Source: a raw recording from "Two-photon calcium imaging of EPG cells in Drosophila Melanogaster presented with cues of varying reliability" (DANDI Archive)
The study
The authors image EPG neurons, the head-direction (compass) cells of the Drosophila central complex, in head-fixed flies walking on an air-supported ball, and ask how cue reliability shapes the head-direction signal and how cues are combined and learned.

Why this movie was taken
One of many recordings across flies and cue conditions, not chosen for what it shows. Adult female, fly 47, 60D05/GCaMP7f; GCaMP7f brightens with calcium. A bright stripe is the only cue, in closed loop (it moves with the fly's turns), after a block pairing stripe and wind. The protocerebral bridge runs across the frame; each half maps all directions. Top: fluorescence, mean of 12 planes, so depth is lost. Bottom: rise above each pixel's 20th percentile in this clip; leftover brain movement also shows. 183 frames, about 0.33 s apart (3 volumes averaged), 0 to 59.49 s; rigid motion correction, smoothing, fixed contrast. Scale not recorded; view rotated, perhaps mirrored. Heading on the ball (cumulative degrees, sampled every 1.5 s): 0 until 6 s, 9 at 9 s, -40 at 10.5 s, between -51 and -19 from 12 to 34.5 s, about -20 from 36 to 43.5 s, -25 at 46.5 s, -55 at 48 s, -62 at the end.

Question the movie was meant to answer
Where along the bridge is EPG calcium raised, and how, if at all, does this pattern relate over time to the fly's heading when a stripe is the only cue?

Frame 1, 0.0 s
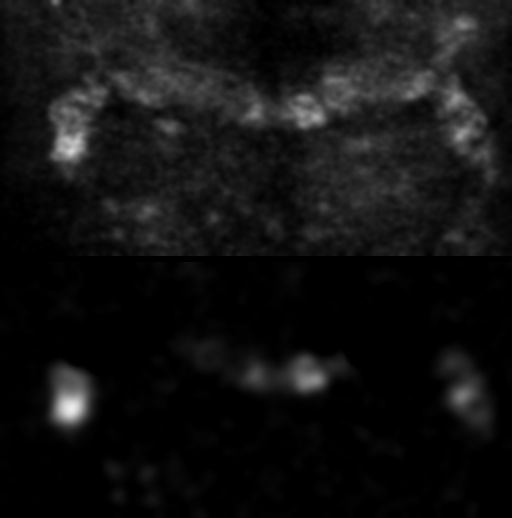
The EPG neurons are the fly's compass. Each has its dendrites in one wedge of the ellipsoid body ring and sends an axon to one glomerulus of the protocerebral bridge, where GCaMP7f reports its calcium. In other work, local excitation and broad inhibition, with EPG partners completing the loop, keep one activity bump on the ring. Turning-related input shifts this bump, and visual ring neurons anchor it to cues through plastic inhibitory synapses. Because each bridge half maps all directions, one ring bump should appear once in each half. The offset between bump and heading is arbitrary, so only changes are informative. Here the stripe is alone after being paired with wind, so the test is whether the bump still follows the fly's turns.

At the start, EPG calcium is raised at both outer ends of the bridge and on both sides of the midline, while the middle of each half stays near its baseline. The outer and inner ends of a half encode neighbouring directions, so these four patches most likely represent one bump straddling the map's seam, not several headings. The strongest pair, one outer end and the medial glomeruli of the opposite half, lies about one map period apart, which fits this reading. Heading is at its zero reference; one frame cannot show whether the bump is stable.

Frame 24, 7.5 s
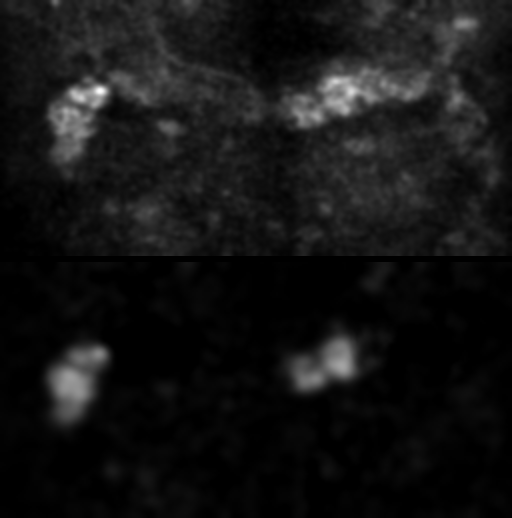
The compass bump moves off the map's seam while the fly's heading hardly changes. At one outer end of the bridge, EPG calcium falls in the outermost glomeruli and rises in their inner neighbours. In the opposite half, it spreads from the medial glomeruli toward more lateral ones. Both patches move the same way along the bridge as the weaker pair fades, as expected of one bump seen twice, which supports the seam reading.

The shift is slow until about 6 s, while recorded heading stays at zero, then quickens by 7.5 s, when inner glomeruli on the arm join in. Heading is only 9 degrees by 9 s, whereas the bump seems to have moved by roughly one glomerulus, so the offset has probably drifted. A still fly may provide little turning input, leaving the network to wander if the stripe anchors it weakly. The late step, with brighter calcium in the newly recruited glomeruli, could instead mark the onset of movement; coarse heading samples cannot decide.

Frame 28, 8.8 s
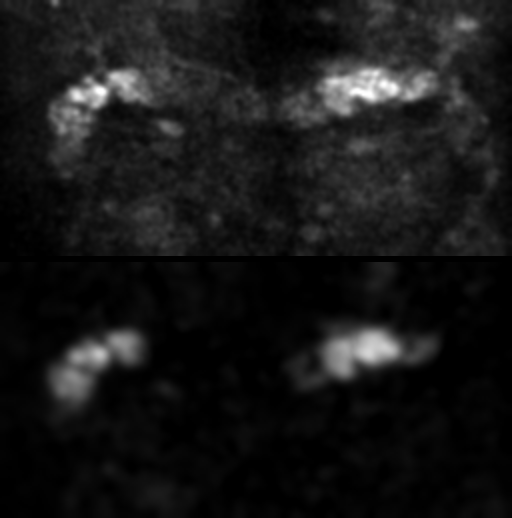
The compass bump keeps travelling the same way along the bridge, now by roughly one more glomerulus, and it strengthens as it goes. In the half where the bump started next to the midline, EPG calcium climbs in the more lateral glomeruli as the medial ones fade. In the other half, it appears in the next inner neighbour as the outer end dims. Most of the handover falls between 8.2 and 8.5 s in both halves, as expected if one ring bump supplies both copies.

Rise ahead with loss behind is what a shifting input would produce, probably from PEN neurons, while broad inhibition silences the trailing EPGs. In other work, bump amplitude increases with movement, so the brighter leading glomeruli favour movement onset over passive wandering, though they do not prove it. One glomerulus spans about 45 degrees, yet heading reads only 9 at 9 s. Either the offset is still changing or a brief turn fell between samples; the swing to -40 by 10.5 s will test whether the bump follows.

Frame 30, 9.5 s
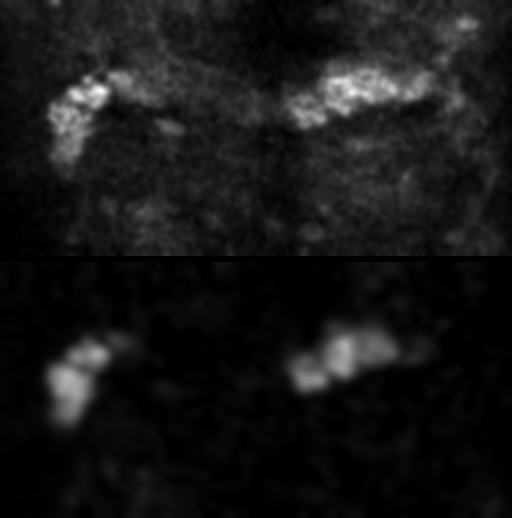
The compass bump reverses. In the half where it had been climbing laterally, EPG calcium returns to the glomeruli next to the midline while the lateral ones dim. In the other half it refills the outer end as the innermost active glomerulus fades. Both copies retreat the same way, by a little over half a glomerulus, about 25 degrees, so this is again one ring bump moving. The handover is done by 9.2 s, and the bump then holds to 9.5 s.

A quick reversal suggests a change in turning input, probably a switch in which side's PEN neurons are more active, rather than slow wandering. The retreat coincides with the one positive heading sample, 9 degrees at 9 s, so it may accompany that small positive turn. The fast advance just before it would then need a negative turn missed between samples, or a change of offset; one pairing cannot settle the sign. The trailing glow is probably partly slow GCaMP7f decay, so the bump's underlying position may be further along.

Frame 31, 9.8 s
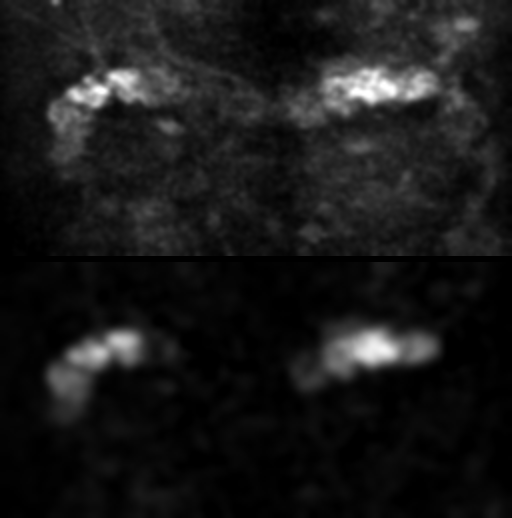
The compass bump turns round again and resumes its original advance. EPG calcium falls in the outermost glomeruli of one half and next to the midline in the other, while the inner and lateral neighbours, respectively, brighten. Both copies shift by a little under one glomerulus, about 35 degrees, within one 0.33 s frame, and the new peaks are brighter than those at 9.5 s. Surrounding landmarks stay put, so the activity moved, not the brain.

About 35 degrees in a third of a second suits a brisk turn, probably with PEN drive shifting the bump and inhibition quenching its trailing side. The dim trailing glomeruli may partly reflect GCaMP7f decay.

The advance falls inside the interval in which heading swings from 9 to -40 degrees, while the preceding retreat fell at the small positive sample. Advance therefore probably accompanies negative turning and retreat positive turning. Unsampled back-and-forth turns or a changing offset remain possible.

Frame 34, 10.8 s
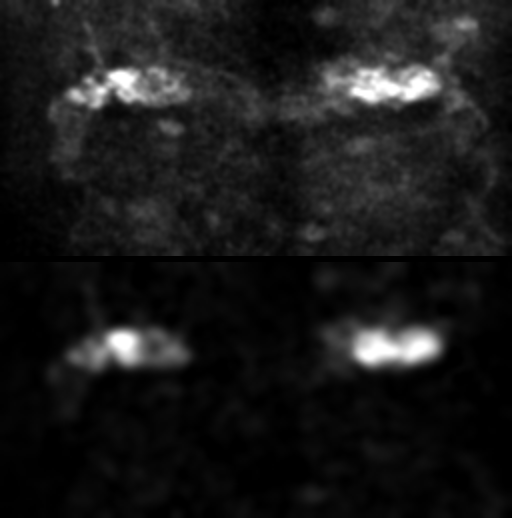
The compass bump finishes its advance and then holds. Most of the step is done by 10.1 s: in one half, EPG calcium climbs in the more lateral of two neighbouring glomeruli until they are nearly matched. In the other half, activity spreads inward while the outer end dims. Afterwards the peaks stay put and only the trailing glomeruli keep fading, as expected from inhibition plus slow GCaMP7f decay.

The halt comes as heading reaches -40 degrees at 10.5 s, so the turn has probably ended, and recurrent excitation now holds the bump. Since 9.5 s the bump has moved roughly one and a half glomeruli, about 65 to 70 degrees, somewhat more than the 49-degree swing. This supports advance going with negative turning. The earlier advance before 9 s remains unexplained by the sampled heading, so offset drift is again plausible there. Both active copies are brighter and more compact than at 9.8 s, perhaps reflecting movement-related drive.

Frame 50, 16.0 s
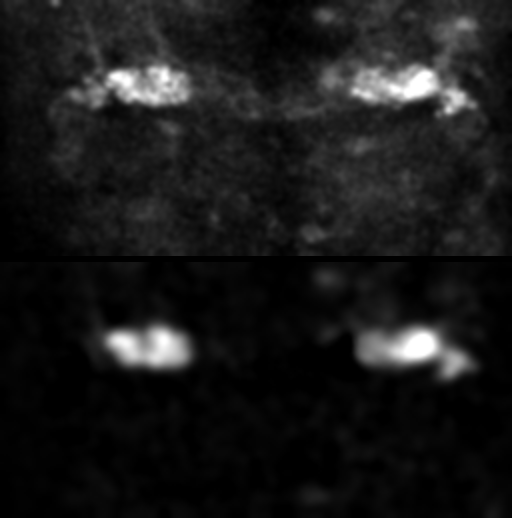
The ring attractor holds its compass bump nearly still for about four seconds, then steps it forward again. Until 15.0 s the same EPG glomeruli lead in both halves, with only small wobbles. This suits the steady heading, sampled at -33 degrees from 12 to 15 s, with recurrent excitation sustaining the activity and the stripe perhaps helping to anchor it.

Between 15.4 and 16.0 s, EPG calcium rises in the inner glomeruli of one half while their outer neighbours fade. In the other half, a more lateral glomerulus lights up as the medial side dims. This paired handover is another advance of one ring bump, by a little over half a glomerulus, roughly 25 to 30 degrees. Recruitment ahead with loss behind again suggests PEN-driven shifting plus inhibition, without a clear gain in amplitude.

If advance accompanies negative turning, this step predicts a more negative heading, and heading does go from -33 at 15 s to -43 at 16.5 s. The direction fits, but the bump moves two to three times as far as the sampled change, so either the turn's extreme fell between samples or the offset also slipped.

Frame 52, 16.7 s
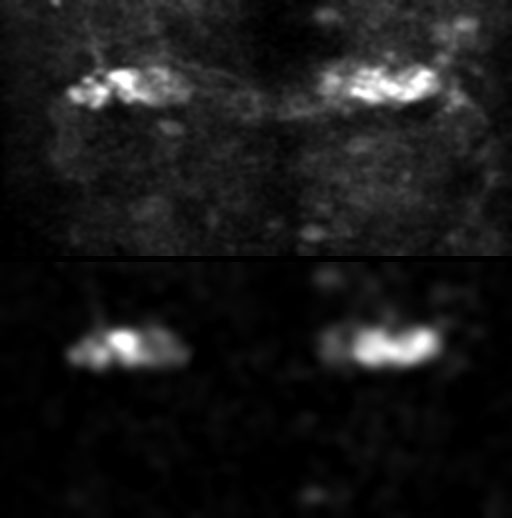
The compass bump reverses and gives back the advance it made just before 16.0 s. In one half, EPG calcium drains from the innermost active glomerulus and returns at the outer edge of the active patch. In the other half, the glomerulus that had lit up on the lateral side fades almost to baseline while medial neighbours brighten. Both copies shift the same way by a little over half a glomerulus, about 30 degrees, and the handover is already under way at 16.3 s and continues to 16.7 s, so one ring bump is moving smoothly. Turning input has probably swung to the opposite PEN population, with inhibition clearing the trailing EPGs.

One copy is now a single sharp peak, the other two nearly equal lobes. In anatomical work, each EPG wedge is one of 16 around the ring and projects to one glomerulus (PMC5440168), and wedges alternate between bridge halves, so the halves sample heading about half a step apart; a bump centred on one wedge could look like this.

The return favours a brief turn and counter-turn over a lasting offset slip at 15-16 s. The one heading sample within it, -43 degrees at 16.5 s, is still on the negative side, so the size of the rebound is not resolved.

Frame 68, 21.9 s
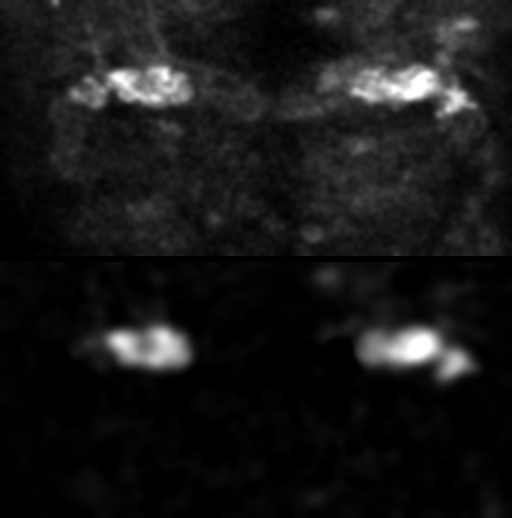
The compass bump rocks back and forth over a narrow stretch of the bridge and ends the interval advanced. It edges forward by 18.0 s, is back by 18.3 s, forward again at 19.3 s, back by 20.3 s, back a little further at 21.2 s, and then swings forward to 21.9 s. At each advance, EPG calcium appears at the lateral edge of the active patch in one half, while in the other it shifts from the outer side toward inner glomeruli. The copies move together, so a single ring bump is swinging, by about 15 to 20 degrees at first and about 30 degrees in the last advance, with no clear change in strength.

Small alternating turns, through left-right imbalance in PEN drive, probably cause this. The largest swing can be paired with heading: the bump is furthest back as heading reads -27 degrees at 21 s, and furthest forward as heading heads for -51 at 22.5 s, so retreat again goes with positive and advance with negative turning. The bump returns to much the same two positions, which favours small turns around an anchored offset over progressive drift, as suggested at 16.7 s. The quicker, smaller swings fall between heading samples, and noise in a weakly anchored network could contribute to them.

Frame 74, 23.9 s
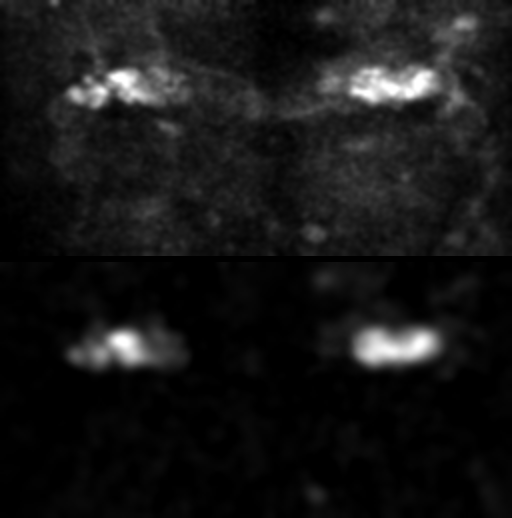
The compass bump slides back by a little over half a glomerulus, roughly 25 to 30 degrees. After holding until 22.2 s, EPG calcium drains from the lateral edge of the active patch in one half while its more medial neighbour brightens. In the other half, the inner glomerulus fades as the outer side refills. Both copies retreat together over about 1.6 s, with about half of the move in the first 0.3 s and a slower tail, and overall slower than the step at 9.8 s. Because the leading glomeruli also rise gradually, slow GCaMP7f decay alone cannot explain the pace; a gentle turn with mild PEN imbalance probably can.

The copies also exchange shape: the two-lobed one becomes a single peak with weak flanks, and the single-peaked one becomes two nearly equal lobes. This strengthens the 16.7 s idea that the halves sample heading half a step apart.

Heading returns from -51 degrees at 22.5 s to -33 at 24 s, so the retreat has the direction expected of a positive turn and is only moderately larger than it. The bump now resembles its 16.7 s state, which again favours movement around a fairly stable offset over slow drift.

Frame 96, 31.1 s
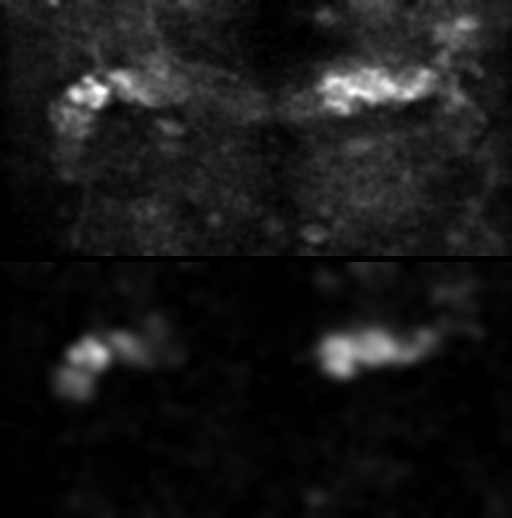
The compass bump rocks, then makes its largest retreat since it settled near 11 s. It is forward at 24.5 s, back by 25.2 s, forward by 26.1 s, back again at 26.8 to 27.1 s and furthest forward at 29.7 to 30.1 s, when EPG calcium peaks in lateral glomeruli of one half and inner ones of the other. By 31.1 s, the lead has passed to a more medial glomerulus in one half, still one step short of the midline, and to the upper part of the outer arm in the other. Both copies move together, so one ring bump has shifted by somewhat more than one glomerulus, about 60 degrees, probably driven by PEN imbalance.

The direction fits where samples fall on a swing: heading is -29 degrees at 27 s, when the bump is back, and rises from -31 at 30 s to -22 at 31.5 s across the large retreat. The size does not, because that rise is only 9 degrees. A missed turn, a bump gain above one or an offset slip could explain the excess.

Calcium is somewhat weaker at 25.2 and 31.1 s, the retreated positions. Bump brightness may therefore depend partly on which glomeruli are active, which weakens my 8.8 s reading of brightening as movement onset.

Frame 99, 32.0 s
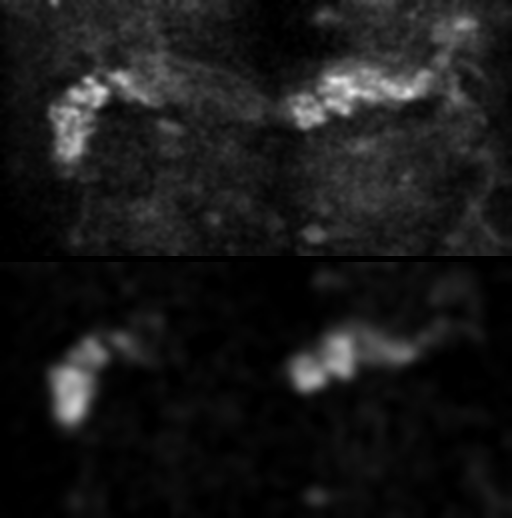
The compass bump darts forward, then makes its fastest retreat since settling near 11 s. By 31.4 s, EPG calcium has risen in lateral glomeruli of one half and inner ones of the other, undoing about half of the 31.1 s retreat. It eases back at 31.7 s, then by 32.0 s fills the outer arm of one half and the glomerulus beside the midline in the other, both weak before.

Both copies jump by a little over one glomerulus, roughly 45 to 60 degrees, in one frame, and by about 70 degrees since 31.4 s, so one ring bump moved. The dim lateral tail is probably GCaMP7f decay plus averaging across the move. Strong PEN imbalance during a quick turn could cause this, and the direction suits heading's rise to -22 degrees at 31.5 s. The jump is far larger than that 9-degree rise, however, so a missed excursion or an offset slip is needed. Whether the bump returns should help separate them.

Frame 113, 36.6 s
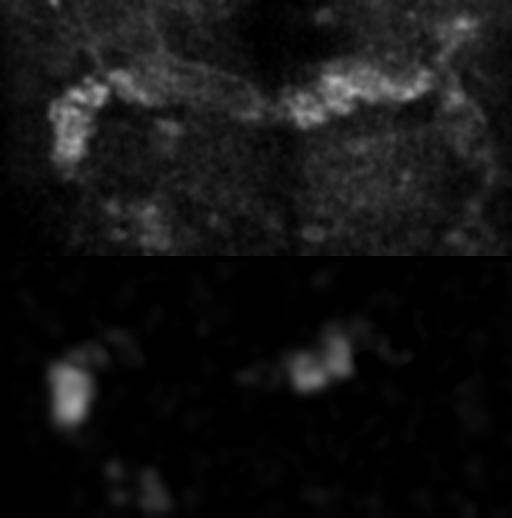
The compass bump retreats further, makes one more excursion, then settles and weakens as the fly's heading becomes steady. At 32.4 s it reaches its furthest point back, near the map's seam, as the outermost glomerulus of one half and the one beside the midline in the other briefly shine brightest. It then swings forward by a little over one glomerulus, about 55 degrees, by 33.0 s, holds until 33.7 s and retreats in both halves by 35.0 s. Heading reads -22 degrees at 31.5 s, -42 at 33 s and -19 at 34.5 s, so the swing forward and back follows a negative turn and its return. This makes a lone offset slip at 32.0 s less likely, although the bump still sits much further back than it did earlier at similar headings.

The same glomeruli then keep the lead through 36.6 s, while the trailing tail fades and the peaks dim. Heading is now about -20 degrees, and the bump lies somewhat forward of its place at heading zero, as the sign rule predicts if the starting offset has been regained.

The outermost glomerulus was far brighter during the fast swing at 32.4 s than any glomerulus in its half is now, with the bump at nearly the same place, so glomerular identity cannot be the whole explanation I suggested at 31.1 s. Reduced movement-related drive probably contributes, with recurrent excitation sustaining a smaller bump; patches appearing below the bridge leave slight focal movement possible.

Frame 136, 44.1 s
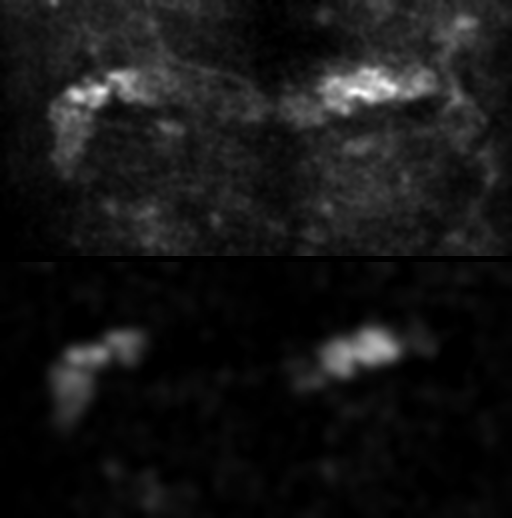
The compass bump drifts slowly while the fly's heading stays steady, then advances and brightens. From 36.6 to 42.8 s the same EPG glomeruli stay active and dim: the outer arm of one half and the two glomeruli nearest the midline in the other. Their balance changes, though. The outermost glomerulus overtakes its inner neighbour and the lateral of the two medial glomeruli loses ground, so both copies slide back by about half a glomerulus, roughly 25 degrees, until about 41 s, then recover by 42.8 s. A faint patch at the opposite outer end around 40.5 to 42.8 s fits a bump near the map's seam. Heading stays within a degree of -20 throughout, so recurrent excitation sustains a small bump but the stripe does not pin it. This supports the passive wandering I proposed at 7.5 s, although slight focal movement could add to so dim a signal.

The advance begins around 43.1 s, and by 44.1 s both copies have moved by roughly one glomerulus, about 50 degrees, with calcium clearly brighter in the leading glomeruli. The dim glow left in the outer arm is probably GCaMP7f decay. Movement onset, with PEN imbalance, would explain both changes. The advance predicts a negative turn, yet heading only goes from -19 at 43.5 s to -24 at 45 s, so an unsampled turn or an offset slip is needed.

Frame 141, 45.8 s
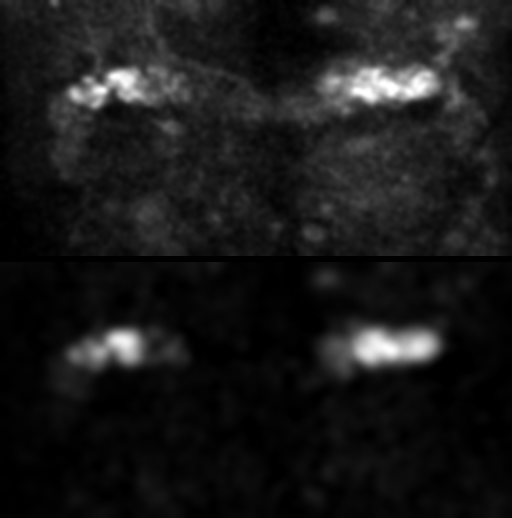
The compass bump keeps advancing and strengthening instead of returning. It steps forward by 44.8 s, slips slightly back at 45.1 s, then advances again, fastest between 45.4 and 45.8 s. In one half, the lateral EPG glomerulus rises from near baseline to almost match its neighbour as the medial one dims. In the other, the outer arm drains, the inner glomerulus takes the lead and the next one inward begins to respond. Both copies therefore carry one bump forward by a little under one glomerulus, about 35 degrees. Sustained PEN imbalance probably pushes it, with movement-related drive raising its amplitude.

The direction predicts negative turning, but heading reads only -24 degrees at 45 s and -25 at 46.5 s. A brief unsampled turn is still possible, though the continued advance makes the quick return that it would need less likely. The bump now lies close to where it was at 21 s, when heading was about -27, so its offset may be shifting back to the one it held then. A general timing mismatch between heading and imaging is unlikely, because the 9.8 to 10.8 s advance and the 33.0 to 35.0 s swing coincided with their turns.

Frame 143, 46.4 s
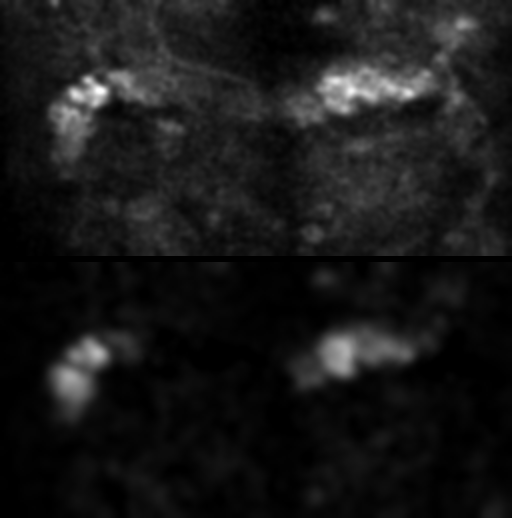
The compass bump retreats, giving back much of its advance since 44.1 s. By 46.1 s, EPG calcium is draining from the leading inner glomerulus of one half while the outer arm refills. In the other half, the lateral glomerulus fades and a more medial neighbour rises, with a weak response beginning beside the midline. The handover continues to 46.4 s. Both copies shift together by roughly one glomerulus, about 45 degrees, so PEN imbalance has probably reversed. The dimmer peaks could reflect weaker movement drive, averaging across the move or glomerular position; the lateral tail is probably GCaMP7f decay.

The bump has come back toward its place during the steady period at -20 degrees but remains roughly one glomerulus forward of it, although heading is -25 at 46.5 s, only 5 degrees away. The retreat revives the brief turn and return that I called less likely at 45.8 s, yet the part of the advance that persists points to some change of offset as well.

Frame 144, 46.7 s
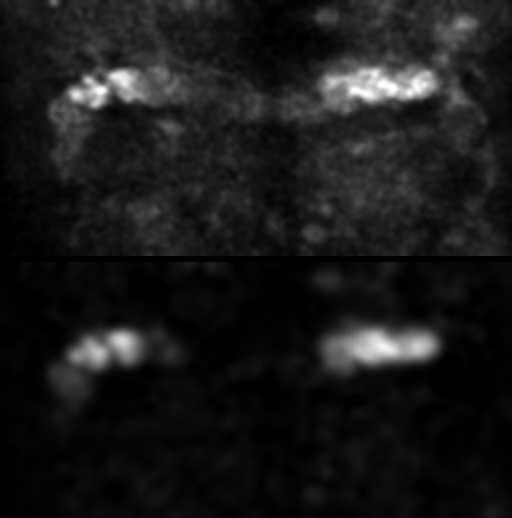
The compass bump advances again and brightens, undoing most of the retreat just seen. In one half, EPG calcium drains from the outer arm, and an inner glomerulus that was weaker at 46.4 s rises to share the lead, with a weak response one step further in. In the other half, the medial glomerulus loses its lead to two more lateral ones, and the weak response beside the midline disappears. Both copies move by a little under one glomerulus, roughly 35 degrees, within one frame, as expected of one bump pushed by strong PEN imbalance. The dim trailing glomeruli are probably GCaMP7f decay.

The advance has the direction my sign rule predicts, and it falls in the interval when heading goes from -25 to -55 degrees, which supports advance accompanying negative turning. The shift already roughly equals that 30-degree change within a single frame early in the interval. The brighter peaks fit movement-related drive, though glomerular position may contribute.

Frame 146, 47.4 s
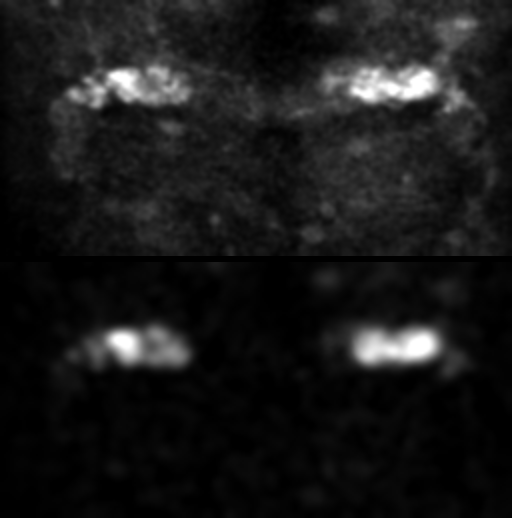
The compass bump continues its advance, slowing as it goes. Most of the step is complete by 47.1 s, with only a small further shift by 47.4 s. In one half, EPG calcium fades from the outer arm and its first inner neighbour, the next glomerulus brightens into the clear peak, and the one further in rises from faint to moderate. In the other half, the medial glomerulus drops to near baseline, the two more lateral ones become the peak, and the glomerulus beyond them begins to respond. Both copies move by roughly half a glomerulus or slightly more, about 25 to 35 degrees, probably because PEN imbalance is easing as the turn ends.

The direction again fits the negative turn toward -55 degrees at 48 s. Since 46.4 s, however, the bump has moved about 65 degrees, well over the 30 degrees sampled, so an unsampled overshoot, a gain above one or an offset change is needed. The sharper, brighter peaks suggest continued movement-related drive, plus clearing of GCaMP7f's trailing signal.

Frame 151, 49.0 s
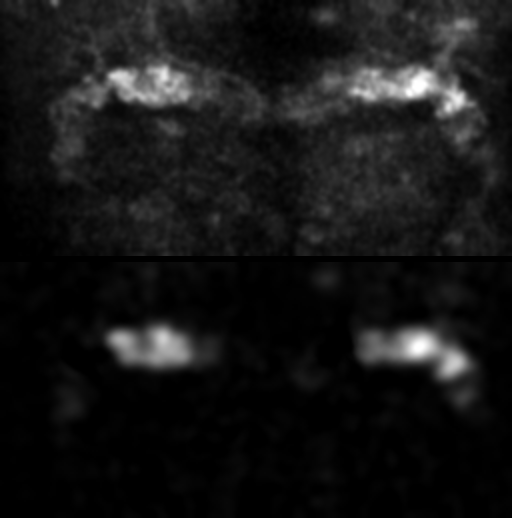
The compass bump advances further, more slowly. In one half, EPG calcium falls in the medial lobe and rises in the glomerulus beyond the peak, with a faint response further out. In the other half, the outer side of the active patch clears and the lead passes inward. Both copies shift by a little over half a glomerulus, roughly 30 degrees, most of it by 48.4 s with a slow creep afterwards, as PEN imbalance probably fades.

Faint glow at the opposite outer end is barely above baseline. It lies nearly half the map away from the bump, so it is more likely leftover brain movement than part of the compass signal.

Heading reaches -55 degrees at 48 s, so the direction still fits. Yet the bump now rests about three glomeruli beyond its steady place at -20 degrees, far more than the 35-degree turn. Because it is not returning, a brief overshoot looks less likely than a gain above one or a changed offset. The slightly dimmer peaks could reflect weaker movement drive or the glomeruli now active.

